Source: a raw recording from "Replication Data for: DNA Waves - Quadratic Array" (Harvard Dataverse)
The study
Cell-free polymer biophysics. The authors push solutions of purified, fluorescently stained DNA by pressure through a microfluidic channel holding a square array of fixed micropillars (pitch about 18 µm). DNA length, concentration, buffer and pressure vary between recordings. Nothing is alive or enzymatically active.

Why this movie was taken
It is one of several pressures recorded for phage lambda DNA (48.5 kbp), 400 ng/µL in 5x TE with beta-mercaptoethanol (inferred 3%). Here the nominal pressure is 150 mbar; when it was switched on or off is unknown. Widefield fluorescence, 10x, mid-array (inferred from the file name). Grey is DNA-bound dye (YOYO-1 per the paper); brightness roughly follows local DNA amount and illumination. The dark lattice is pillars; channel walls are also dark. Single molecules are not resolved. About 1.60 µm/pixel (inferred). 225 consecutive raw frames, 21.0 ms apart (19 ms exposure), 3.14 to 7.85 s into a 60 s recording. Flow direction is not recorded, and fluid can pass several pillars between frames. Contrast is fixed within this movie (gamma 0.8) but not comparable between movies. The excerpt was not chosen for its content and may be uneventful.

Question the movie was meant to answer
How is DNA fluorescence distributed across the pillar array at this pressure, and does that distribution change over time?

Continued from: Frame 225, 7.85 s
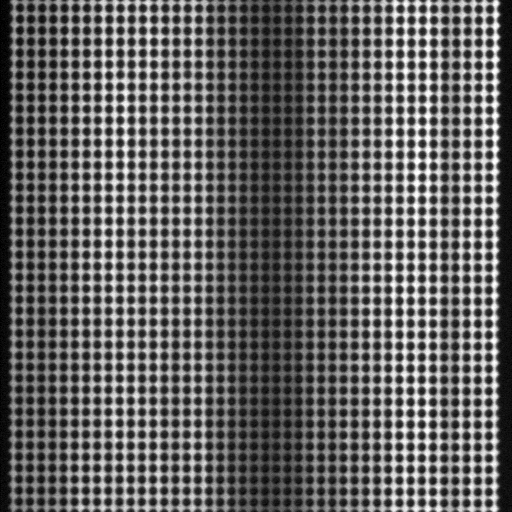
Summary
Pressure pushes overlapping lambda DNA coils between fixed pillars, where flow should stretch them and store elastic stress. YOYO-1 reports how much stained DNA is present, not its stretching. From 3.14 to 7.85 s the solution flowed steadily along the pillar columns: faint DNA-richer and DNA-poorer patches all travelled one way at roughly 0.3 mm/s, about a third of a pillar spacing per frame. A compact dark spot, probably a particle or bubble, crossed the view in one gap of the lane between about 3.96 and 5.41 s, at 0.55 mm/s. A molecule thus meets some 25 pillars within the 1.43 s relaxation time reported for this kind of solution (PMC10893274).

DNA stayed unevenly shared across the channel. A probably DNA-poor lane, about five columns wide at its core, ran lengthwise near mid-channel between brighter threads, the brightest near one wall. The one slow change was at the lane's sharper flank. The step there grew from about 1.2-fold to about 1.35-fold, upstream first and downstream about 1.8 s later, so it was probably carried in by the flow. No large wave, oblique band, deposit on pillars or overall loss of signal appeared.

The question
The movie answers largely. Fluorescence is dim mid-channel and brighter on both sides, with narrow lengthwise threads, and this form persists while about two view-lengths of solution pass. It does change slowly: the sharper flank steepens and the lane widens by under a column, while single threads gain or lose about 5%. Total brightness stays within about 1%. In recordings of the same kind of array at 300, 400 and 1500 mbar the lane is absent, which argues against lighting or the pillars as its cause, and at 1500 mbar strong oblique bands are plain, so waves like those would have been seen here. The movie cannot show whether the unevenness is DNA amount or staining, and 4.7 s, about three relaxation times, cannot exclude slower waves or drift.

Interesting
First, the lane is probably an inherited stream of DNA-poor or poorly stained solution. I am fairly confident that it is not lighting, but unsure of its origin. Following it back to the inlet and repeating with thoroughly mixed, evenly stained DNA would separate these.

Second, the flank steepens from upstream to downstream at about 0.4 mm/s, close to the speed of the patches. A changing supply explains this better than sorting by flow in view; confidence is moderate. A longer recording at several positions along the array would test it.

Third, patches keep their identity for about half a second, or roughly ten pillars. They may be uneven solution sheared as it travels, or weak elastic fluctuations; confidence is low. Tracer beads, which would give the fluid's speed separately from the patches', and polarization imaging, which reports stretching, would decide. The spaces between successive pillars in a column are also about a fifth dimmer than the gaps beside them, perhaps an early form of the depleted zones known from such arrays (PMC10893274). A zero-pressure recording would show whether that is flow or geometry.

